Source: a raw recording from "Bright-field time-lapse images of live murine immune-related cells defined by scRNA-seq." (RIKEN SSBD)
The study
The depositors filmed single live mouse cells, then isolated each with an automated cell picker and profiled it by single-cell RNA sequencing, which gave its type. One set covers three cell lines (T cell, leukemia, hematopoietic progenitor), apparently imaged as a mixture (inferred from the file name); another covers primary blood CD4+ T, CD8+ T and B cells.

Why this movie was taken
It is one of many recordings linking a cell's label-free appearance over time to its sequenced type. This cell was assigned to the hematopoietic progenitor line. Greyscale bright field, Nikon Ti2-E, 20x objective, one focal plane; brightness is optical contrast and depends on focus, not a reporter. 30 frames, 1 min apart, 0 to 29 min. The field is a 32 x 32 µm crop, enlarged 4x to 0.08 µm per pixel, with fixed contrast and no averaging. The crop appears re-centred on the cell in each frame (inferred), so travel across the dish cannot be read. No treatment, stimulus or control is recorded; medium, temperature and substrate are unknown.

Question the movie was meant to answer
No specific question is recorded; what do this cell's outline, surface and internal texture look like over 29 min, and do they change?

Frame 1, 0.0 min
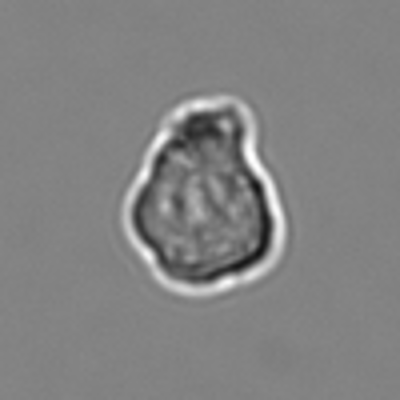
This is a single living mouse hematopoietic progenitor-line cell, a proliferative blood precursor that normally grows in suspension or loosely attached. In cells of this kind a large nucleus fills most of the volume, wrapped by a thin cytoplasm with mitochondria and vesicles. Under the membrane lies an actomyosin cortex, whose tension pulls the cell toward a sphere; local actin polymerisation, or pressure pushing membrane out where the cortex is weak, breaks that symmetry. With no label and no stimulus, the recording tests how much this cortex and the cell's contents rearrange on their own over half an hour, before sequencing gives the cell its identity.

The cell is already polarised rather than round: a body about 11 µm wide narrows through a shallow neck into a blunt protrusion, giving a total length near 14 µm. The protrusion holds dense material and a small refractile spot, probably organelles or folded membrane; it could be a leading lamellipod-like front, a large bleb or a trailing uropod, and one frame cannot say which. The mottled body probably combines nuclear chromatin with overlying organelles, since no nuclear boundary is clear. The continuous, sharp margin suggests an intact cell, and its shallow undulations suggest uneven cortical tension.

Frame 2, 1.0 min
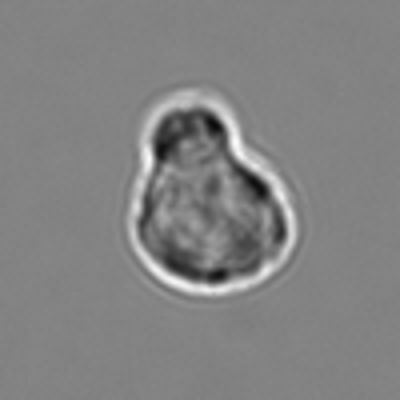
The cell is travelling with its body in front and its protrusion behind. Fixed background marks slide past it toward the protrusion side, so it advances about 4.5 µm in this minute, roughly a third of its length. The path runs within about 30 to 45° of the body end of its axis, so the protrusion is more likely a trailing uropod than a leading lamellipod. In amoeboid leukocytes, myosin contraction drives the uropod while short-lived protrusions extend the front (PMC9869768). One step cannot exclude passive drift.

As it moves, the protrusion rounds into a knob about 6 µm wide, set off by a sharper neck, and the body bulges into a shoulder on the forward side. The leading end loses its shallow dents and becomes a smooth arc. Total length stays near 14 µm, which fits contents and surface being redistributed. Probably, contractile actomyosin narrows the neck while pressure rounds both compartments. The knob holds dense, textured material, which argues against a freshly formed bleb. Rolling or focal change could add to the shifted internal texture, so it cannot be read as organelle transport.

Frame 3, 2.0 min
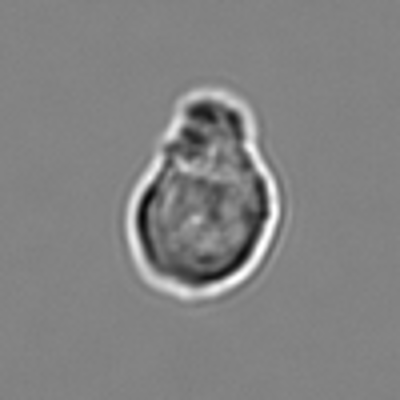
The cell keeps travelling body first, though more slowly, advancing about 2.7 µm, while the cortex between its two compartments changes shape. The protrusion stays on the rear half, within about 25 to 50° of directly behind, so polarity outlasts the local contours. The shoulder beside the neck has flattened and the opposite flank now bulges, turning the sharp neck into a more gradual taper. The body narrows from about 11.5 to 10.5 µm, while total length rises only slightly. Tension probably shifted around the cortex and pushed the contents toward the slacker side, though a roll about the long axis could look similar. The neck tightening suggested at 1.0 min was therefore not a sustained constriction.

The protrusion is narrower and lumpier, with several dense clumps and a small bump on its flank, as if membrane is ruffling or folding over packed organelles. A paler band separates it from a smoother, rounded interior that is probably the nucleus. A nucleus in the advancing body with organelles gathered in a trailing knob fits a leukocyte uropod, although nothing here labels either.

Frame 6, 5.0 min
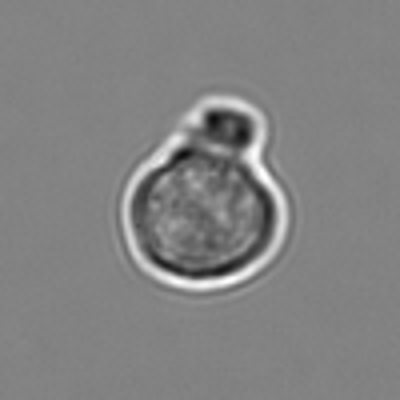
The cell draws most of its trailing protrusion into the body and rounds up, mainly in the last minute, as it continues body first for about 10 µm at 2.5 to 4 µm per minute. At 3 and 4 min the protrusion is still a broad, granular compartment that opens widely into the body, about 6 µm across at 4 min. By 5 min only a dense knob about 4.5 µm wide remains behind a sharp neck, while the body has widened from about 10 to 11.5 µm and become nearly circular. Total length falls by about 1 µm, which fits contents returning to the body rather than being lost.

Probably, actomyosin contraction at the rear drives this cytoplasm forward, as in uropod retraction, and even cortical tension rounds the body. The minute of sharpest retraction is also the slowest of the three, so this contraction does not produce an immediate forward burst. Tilting of the protrusion out of focus could also shorten it. The pale band across the neck may be a tight constriction or an optical edge, so it does not show that the knob has detached. A soft bulge on one flank at 3 min is gone by 4 min, possibly a short-lived bleb.

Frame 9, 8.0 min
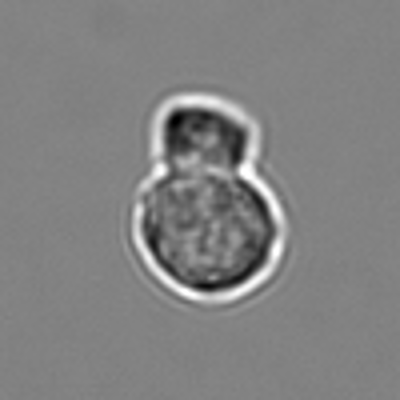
The cell reverses the retraction seen at 5.0 min and refills its trailing protrusion, so the rounding was one phase of a repeated shape change made on the move. By 6 min the dense knob has become a compartment about 6 µm wide that opens broadly into the body. The body narrows to about 10 µm and turns angular, and its leading end bulges into a pale cap bounded by a curved line, possibly a bleb lifting off its old cortex. Travel then quickens from about 2 to 6 and 7 µm per minute, which fits extension at the front, though one such pairing is weak evidence. At 7 min the body widens to about 11.5 µm and swells beside the neck. By 8 min the protrusion is about 6.5 µm wide and 5 µm long, with indentations on both sides of the neck.

Narrowing of the body as the protrusion fills fits cortical contraction pushing cytoplasm back and forth through a deformable neck. Rocking against the focal plane could produce part of this, and one-minute sampling may miss faster cycles. Dense clumps stay in the rear protrusion throughout, probably organelles held there, while the smoother, probably nuclear mass stays in the body.

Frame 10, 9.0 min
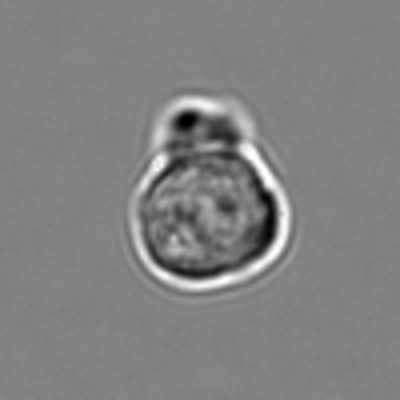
The cell again shortens its trailing protrusion and takes much of it into the body, a second retraction like that at 5.0 min, this time during a fast step of nearly 7 µm. The protrusion now lies within about 15° of directly behind. It drops from about 5 to 3 to 4 µm long, total length falls by about 1 µm and the body widens slightly. Its neck indentations open into straight, sloping shoulders, so the body tapers into the stub rather than being pinched from it. Probably, the rear cortex contracts while the neck relaxes, letting cytoplasm return toward the front. The stub's edge has blurred while the body's stays sharp, so tilting out of focus could account for part of the shortening.

The returned volume seems to be accommodated unevenly: one flank of the body swells into a broad bulge beginning at a small notch, perhaps where the cortex is slacker. Dense clumps remain in the stub. A compact dark spot inside the body may be a nucleolus, but a focal shift could also have revealed it.

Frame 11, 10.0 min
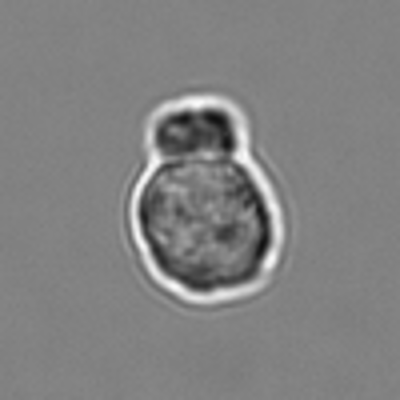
The cell lengthens again while advancing about 4.7 µm almost straight away from its protrusion, so its shape axis and its path now coincide. Total length rises by about 1 µm, partly because the protrusion reaches about 4 µm again and partly because the body stretches slightly as its flank bulge disappears and its width falls from about 11 to 10.3 µm. Probably, cortical tension rises along the flanks and pushes the contents toward both ends. The leading end is now angular and faintly dented.

The protrusion is again a broad, blunt compartment about 6 µm wide, joined to the body at distinct neck angles and packed with dense material. Its edge is sharp all round, so tilt or defocus probably explains more of the shortening at 9.0 min than that note allowed; refilling and a return to focus cannot be separated. A compact dark spot persists in the body but lies about 1.5 µm farther from the neck. If it is the same structure, persistence modestly favours a nucleolus, carried by nuclear shift or rotation, although a vesicle or organelle cluster remains possible.

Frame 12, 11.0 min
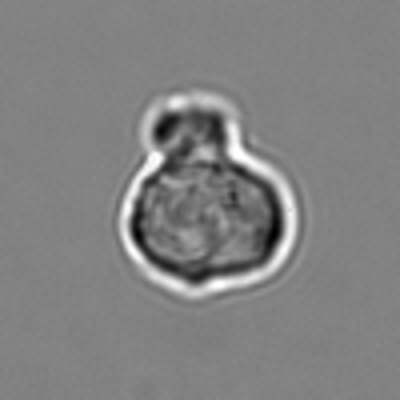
The cell now spreads sideways as it moves forward about 3.4 µm, more slowly than in the minute before, reversing the narrowing at 10.0 min. The body widens from about 10 to 12 µm while total length falls by less than 0.5 µm; its projected area rises only about 5%, so its contents are probably redistributed rather than gained. Both flanks bulge, one more strongly, while the neck narrows slightly to about 5.5 µm, which fits higher tension at the neck and slacker flanks; flattening or a roll could contribute.

The leading end sharpens from an angular contour into a small point. A local actin-driven extension or an attachment could form it, but a stiff cortical patch or a fold would look similar. The trailing protrusion leans to one side, and its softer outer edge suggests tilt.

A curved line inside the body bounds a rounded region, possibly the nuclear edge or a nuclear fold. The compact spot is no longer recognisable, with only smaller specks nearer the neck, which weakens the nucleolus reading at 10.0 min.

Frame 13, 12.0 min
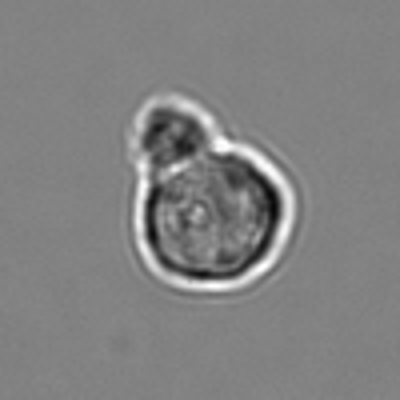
The cell rounds its body and swings its protrusion about 20° to one side, which brings it almost directly behind the direction of travel. It advances about 4.2 µm on an unchanged course, so the swing realigns the rear with the path rather than turning the cell. The body narrows from about 12 to 11 µm as both flank bulges subside and total length rises slightly. Probably, more even cortical tension is pulling the body back toward a sphere. The point at the leading end has smoothed away, which weakens the idea of a lasting attachment or stiff patch there, though brief adhesion followed by release remains possible.

The protrusion is now a compact knob about 5 µm wide. Its neck is uneven, notched on one side but nearly continuous with the body's flank on the other, which fits bending by asymmetric cortical contraction; whole-cell rotation could add to the swing. Dense clumps remain in the knob, while the curved line in the body is no longer clear, leaving its nuclear reading unsupported. A new bright, ringed spot could be a vesicle or droplet slightly out of focus.

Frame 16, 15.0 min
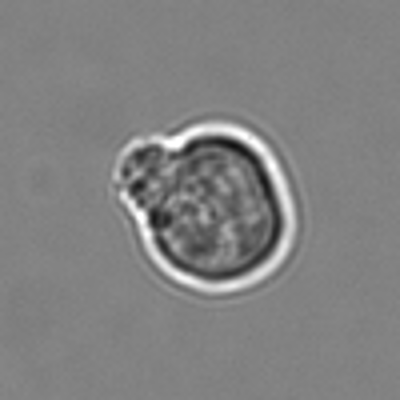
The cell draws in much of its trailing protrusion for a third time and, mostly in the last minute, swings what remains around the body's flank. Meanwhile it advances nearly 15 µm on a steady course, with the fastest step, about 7 µm, in that same minute. At 13 min the protrusion opens broadly into the body and the leading end is briefly faceted. By 14 min it is a short, wide cap against a rounder body, and by 15 min a lumpy knob about 4.5 µm wide beside a body about 12 µm long. Return of cytoplasm probably fills the body, with asymmetric cortical contraction shifting the protrusion roughly 30° within a minute, to nearly 40° off the line of travel. Whole-cell rolling could give the same swing and shortening. The course does not change with it, so the rear can be displaced for a time without steering the cell.

Separate dense granules fill the knob, and one clump sits where it meets the flank, perhaps organelles re-entering the body. The smooth, dark cap at 14 min was probably out of focus, so the granules need not be new.

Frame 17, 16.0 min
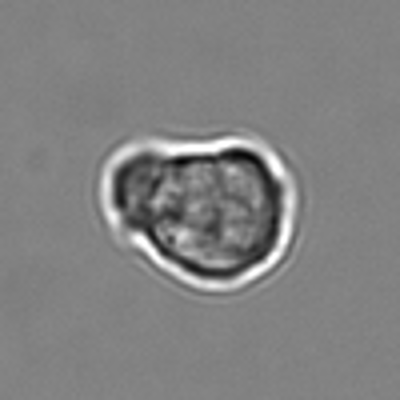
The cell nearly pauses, advancing only about 2 µm, its slowest step so far, while it refills its protrusion for a third time and reverses the retraction that ended at 15.0 min. The lumpy knob has become a smooth-edged compartment about 6 µm wide that opens broadly into the body. The body narrows by up to 1 µm across the protrusion's axis. The protrusion keeps roughly the direction it swung to by 15.0 min, more than 60° off the line of this short step, so shape and travel are poorly aligned just when the cell slows. A slow, misaligned step is what a loss of front-to-rear coordination would produce, but one instance cannot show cause.

One flank has changed from a convex arc to a flat, slightly concave wall between the protrusion and a new corner of the body, while the opposite margin is faceted. Probably, contraction of that flank's cortex squeezes cytoplasm into the protrusion, though rolling could also expose a flatter profile.

The protrusion's granules have given way to blurred texture and a stronger dark rim, which fits a focal change as well as dilution by incoming cytoplasm. Dense clumps now lie at the neck and just inside the body, but individual ones cannot be matched.

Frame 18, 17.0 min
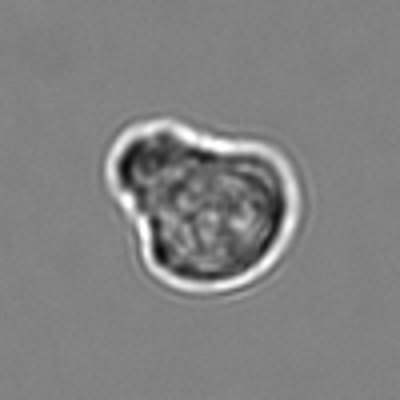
The cell moves off again, advancing about 5.4 µm on a course turned about 20° from the one it held before 15 min, and swings its protrusion back by about 20° so that it lies directly behind. Shape and travel are therefore realigned. The protrusion stays about 6 µm wide and broadly open to the body, so reorientation here does not depend on its emptying first, and total length changes little. Across the neck, the opposite flank swells from a sloping wall into a rounded shoulder, while the facets and far corner smooth into an arc at the front. Probably, cortical tension relaxes and evens out around the body as contraction shifts to both sides of the neck, bending the protrusion. In-plane rotation of the whole cell could supply much of the swing, but not all of the new shoulder.

Curved lines now run parallel to the leading margin, as one did at 11.0 min. They could be nuclear edge or folds, but optical fringes look similar. The clumps at the neck are more dispersed, and none can be traced between frames.

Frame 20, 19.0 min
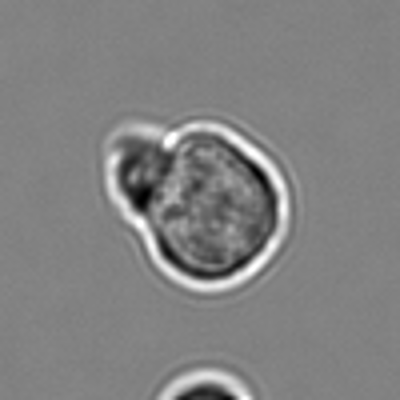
The cell travels about 8.5 µm with its protrusion close behind the line of motion, sharpens the boundary between its two compartments, then draws in and partly rounds up its protrusion again. By 18 min the broad opening has gained a notch on one side and a pale band across it, while the body is a smoother oval. By 19 min the protrusion looks about 1 µm shorter, and the body has lengthened to about 12.5 µm across the protrusion's axis, swelling into a shoulder beside the deeper notch. Probably, cortical contraction at the neck and protrusion drives cytoplasm into the slacker flank. The protrusion's outer edge has blurred while the body stays sharp, so tilt could explain part of the shortening. Dense clumps remain in the protrusion, again matching organelles held there.

A second rounded object, probably a cell, is in view from 18 min, and the gap closes from about 9 to 10 µm to 7 to 8 µm without contact. Its near edge keeps its place against the background, so the filmed cell is the one approaching, body first. This further supports reading the protrusion as a trailing uropod.

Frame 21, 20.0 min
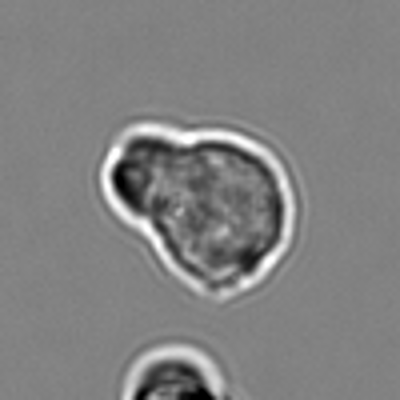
The cell advances about 3.3 µm with its protrusion trailing, opens its neck again, partly reversing the 19.0 min retraction, and forms a second asymmetry on the front half of the body. The neck widens by roughly 1 µm as its deep notch shallows, and the protrusion's rim is sharp again. Total length barely changes, so refocusing probably accounts for some of the apparent refilling.

Meanwhile, part of the smooth front becomes a blunt corner, about 50° to the side of the line of travel and facing the neighbour, as one adjoining flank changes from an arc to a nearly straight wall. A bright V-shaped line lies just inside a thin, weak-edged cap at the corner, with a dense clump beside it. Probably, flank contraction pushes cytoplasm toward a slacker cortex there; a small bleb, actin-driven extension, fold or tilt could look similar.

The neighbour still keeps its place against the background, so this cell's travel has closed the gap to about 5 µm, without visible contact. The corner could face it by coincidence, since similar points and facets appeared at 10.0 to 11.0 min without it in view.

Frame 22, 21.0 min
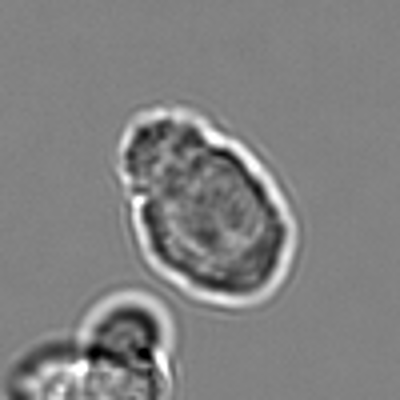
The cell stretches and speeds up, advancing about 6.3 µm as it lengthens by about 1.6 µm, its body narrows by nearly 1 µm and its protrusion swings about 30° to lie directly behind the line of travel. Probably, flank contraction drives the contents lengthwise and bends the broad neck, so that front extension and rear alignment coincide; rotation or tilt of the whole cell could contribute to the swing. Separate dense granules replace the protrusion's dark cap, which fits a focal change more simply than newly arrived organelles.

The body corner with its V-shaped line has become a smooth arc, so it was transient. Its loss as the gap to the neighbour closes to about 3 µm weakens the idea of an extension directed at it. No contact is visible. The neighbour's near edge has shifted by less than about 1 µm since 18 min, so this cell's own travel closes the gap, and a current sweeping both along is unlikely. The neighbour now shows a small lobe on a larger body, either a second polarised cell or two touching cells.

Curved lines inside the body outline a rounded region set 2 to 3 µm back from the front margin. That spacing modestly favours a nuclear edge over edge fringes.

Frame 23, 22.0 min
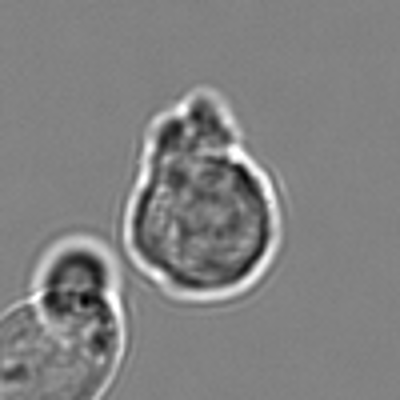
The cell passes close to its neighbour, advancing about 6 µm on the same course, and partly reverses its lengthening: it shortens by nearly 1 µm, its body widens from roughly 10 to 11 µm and rounds up, and its protrusion becomes lobed as its axis swings almost another 30°, to about 35° off the path. The broad, blunt compartment is now a narrow tip beside a lower lobe. Probably, the rear cortex contracts unevenly, returning cytoplasm to the body while slacker patches stay pushed out as bumps; ruffling, folding or a change in tilt could look similar. Its neck is also asymmetric, with a notch and pale band on one side and a smooth slope into the flank on the other, so this is not even constriction.

Dense clumps stay in both lobes. The rounded nuclear outline suggested at 21.0 min is much less distinct, so that reading remains tentative.

The neighbour now lies beside the body flank, about 1 to 2 µm away, without clear contact or a local bulge. Its lobe has shifted less than about 1 µm since 18 min, while this cell has covered about 19 µm, which argues strongly against both drifting in a current. The neighbour's dense granules line the junction between its lobe and larger body, modestly favouring one polarised cell.

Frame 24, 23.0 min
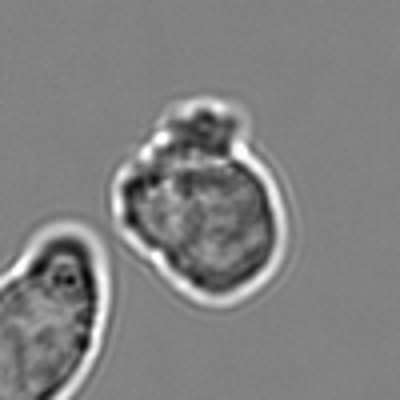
The cell slows, advancing about 2.5 µm, and its course turns by about 35°, so that it now moves directly away from the position its protrusion swung to by 22.0 min. Here the rear moved first and the path followed. The protrusion broadens and shortens while the body spreads sideways, continuing the redistribution of contents begun at 22.0 min. The narrow tip becomes a blunt, ragged cap. On the side of the former lower lobe, the body swells into a shoulder lined with dense clumps, probably organelles carried in with returning cytoplasm, though a roll could expose them. Below it, the flank facing the neighbour straightens and the leading end turns angular. A visible gap of roughly 2 µm remains, so uneven cortical tension explains the flat wall better than direct pressing.

The neighbour's near end withdraws by 1 to 2 µm, its first clear movement, and its lobe merges into a continuous tapered end, which strongly favours one polarised cell over two touching cells. Granules that lay at the lobe's base now sit inside it. Probably, a lobe with relatively clear contents received cytoplasm as its neck widened, although a focal change could have revealed granules already there.

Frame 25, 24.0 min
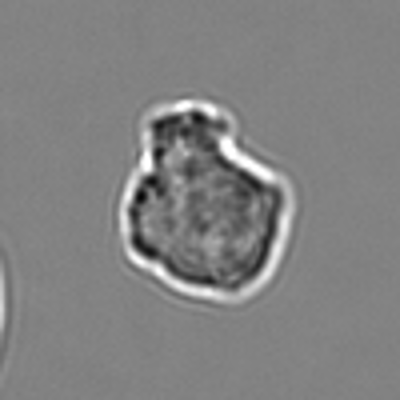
The cell advances about 4.2 µm with its protrusion trailing and refills that protrusion through a reopened neck, reversing the retraction of 22.0 to 23.0 min. The ragged cap becomes a blunt compartment about 6 µm wide with a sharp rim, and continuous texture replaces the pale band at its base. Total length rises only slightly, so refocusing probably adds to the apparent filling. The flank away from the neighbour turns from a convex arc into a straight wall ending in a corner, as happened during refilling at 16.0 min; its contraction probably pushes cytoplasm through the neck. The shoulder opposite keeps its dense clumps, so those organelles need not follow the returning cytoplasm.

The gap to the neighbour opens from about 2 to 10 µm within a minute, mostly because the neighbour's near edge pulls back by about 7 µm. With no visible tether, this argues against firm adhesion, and the two cells going different ways shows that they move independently. A new flat wall on the side away from the neighbour supports cortical tension, rather than pressing, as the cause of such facets. A small notch persists on the flank that faced it, making a large roll less likely here.

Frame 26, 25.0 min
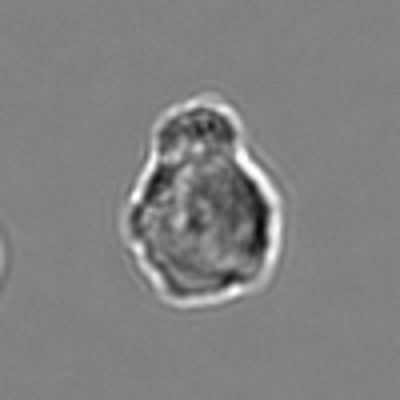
The cell travels about 5 µm with its protrusion trailing and becomes more symmetrical about its axis, as its body narrows from roughly 12 to 11 µm and the protrusion rounds into a dome. Total length rises by no more than about 1 µm. The corner and straight wall of 24.0 min soften into a convex flank, while the opposite shoulder flattens into a slope, so both sides now taper into a slightly wider neck. Probably, cortical contraction has shifted to that shoulder, pushing cytoplasm toward both ends. Dense material still caps the protrusion, and the shoulder's clumps have blurred into a dark band, so their movement cannot be followed.

At the leading end, the margin pushes out locally by about 1 to 1.5 µm, ending at a dense notch. A curved line inside it encloses a thin, paler rim. This could be a small bleb lifting from its old cortex at the front, as at 6 min, but a nuclear edge, fold or focal fringe could look similar. The neighbour stays about 10 µm away, so this change needs no contact.

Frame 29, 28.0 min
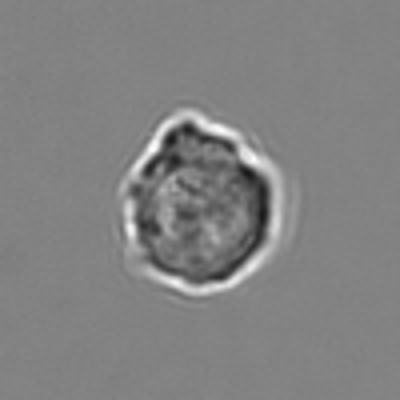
The cell accelerates, covering about 20 µm at roughly 5, 6 and then 8.5 µm per minute, while it passes through one more shortening and lengthening and then rounds up. By 26 min it is about 1 µm shorter, with a wider body and a smooth front, so the bleb-like rim of 25.0 min was brief. By 27 min it has lengthened by nearly 2 µm into a lemon shape: the protrusion opens broadly into the body, and the opposite, leading end tapers to a blunt point, probably where flank contraction pushes contents forward. During these two minutes the protrusion lies about 60° off the path. By 28 min the course has turned back into line with it and the cell is over 2 µm shorter, with a nearly circular body and a low, lobed stub. This is the fastest step so far, so speed does not depend on a long protrusion. Its projected area falls, so it has probably become taller rather than lost volume, although tilt could contribute.

Dense clumps now lie from the stub along one flank, outside a rounded region about 8 to 9 µm wide. This strengthens the nuclear reading, with organelles confined to surrounding cytoplasm. The neighbour is out of view from 26 min, so these changes need no nearby cell.

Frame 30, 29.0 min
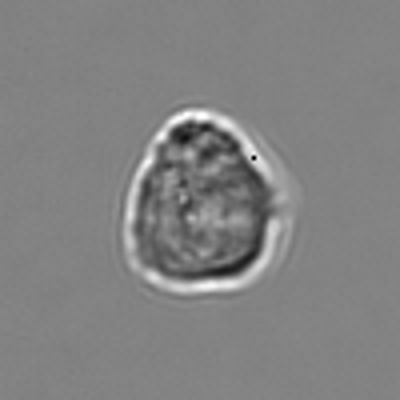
The cell keeps moving fast, about 8.5 µm in this minute with its stub trailing, and begins to refill its protrusion after the 28.0 min rounding, changing from a lobed stub on a round body into a pear shape without lengthening. The stub becomes a smooth dome, its neck notches nearly disappear, and the opposite end flattens. One flank straightens into a slope ending in a corner, as in earlier refilling, which fits flank contraction pushing cytoplasm into the protrusion. The corner's margin is faint and interrupted; a small bleb, fold or defocus could each explain it.

Dense clumps cap the dome but are no longer distinct along the opposite flank, so organelles may have shifted or the cell may have rolled. Two small refractile spots, perhaps vesicles, now overlie the body, and the rounded nuclear outline has blurred, leaving the nuclear reading probable but unproven.

Over 29 min, the cell stays intact and undivided and ends about 131 µm from its start along a path of about 138 µm, its dense-filled protrusion on the trailing half throughout. This fits amoeboid crawling with a uropod, with volume repeatedly redistributed on the way, better than cortical oscillation in place.

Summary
This hematopoietic progenitor-line cell travels steadily with a large body, likely filled mostly by nucleus, in front and a smaller, dense, probably organelle-rich protrusion behind. Fixed background marks show it moving about 131 µm net along a path of about 138 µm, averaging 4.7 µm per minute and ranging from 2 to 8.5. The protrusion stays within about 70° of directly behind and usually within 45°, so it is best read as a uropod, as cultured human blood progenitors form when they polarise (PMC2794375). Probably, an actomyosin cortex under shifting tension drives both the travel and the exchange of cytoplasm between the compartments. The cell draws in much of the protrusion by 5 min, refills it by 6 to 8 min, shortens it at 9 min and extends again at 10 min. It spreads sideways at 11 min, then swings the protrusion around its flank between 12 and 17 min, nearly pausing at 16 min. Further cycles follow at 19 to 20 and 22 to 24 min. It approaches a stationary, polarised neighbour to about 1 to 2 µm at 22 min without visible contact, and by 24 min the neighbour has pulled away. The cell accelerates from 25 min, rounds up at 28 min and begins refilling at 29 min. Rolling, tilt and focal change probably contribute to some shape changes. The cell neither divides nor breaks up.

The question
The movie answers the question clearly for outline and partly for surface and texture. The outline changes nearly every minute around one recurring trailing protrusion: pear-shaped at 0 min, body with a short stub at 9 min, sideways protrusion at 16 min, lobed at 22 min, nearly round at 28 min and pear-shaped again at 29 min. The margin passes from smooth arcs to facets, notches and small bulges (10 to 12, 20, 25 and 29 min), some at the leading end (6, 11, 25 and 27 min), but membrane folds, blebs and actin-driven edges cannot be distinguished. Dense clumps recur in the protrusion, while a rounded, probably nuclear region is clearest at 21 and 28 min. One focal plane and one-minute sampling prevent tracking of individual organelles.

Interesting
1. The cell follows an almost straight path, body first, for half an hour with no recorded stimulus. This could be persistent amoeboid crawling; the mean is near the lower end of dendritic-cell speeds and far above mesenchymal ones (PMC8184920). The neighbour stays put while this cell covers 19 µm toward and past it, which argues against a current, but a round progenitor-line cell in another recording also shifts up to 10 µm in a minute, so passive carriage of a loosely attached cell is not excluded. Confidence in the travel is high, in crawling moderate. Tracking all cells and beads in the well, with and without an actin or ROCK inhibitor, would test it.

2. Dense material stays biased toward the rear through repeated emptying and refilling. In migrating T cells, mitochondria and endo-lysosomes gather in the uropod, where they support myosin activity and speed (PMC13503823). I am fairly confident of the bias, not of the organelles or its cause; exclusion by the nucleus would look the same. Mitochondrial, lysosomal, centrosome and nuclear dyes would test this.

3. Protrusion length and shape cycle at irregular intervals of a few minutes, often with a flattened flank during refilling (16, 24 and 29 min), yet total length shows no clear relation to step speed. This could be an oscillating contractile cortex only loosely coupled to propulsion. Confidence is moderate because tilt mimics shortening and sampling is coarse. Three other progenitor-line cells from this set stay near round without a lasting knob, so this form is a state, not a signature of the line. Fast three-dimensional imaging of actin and myosin would test it.

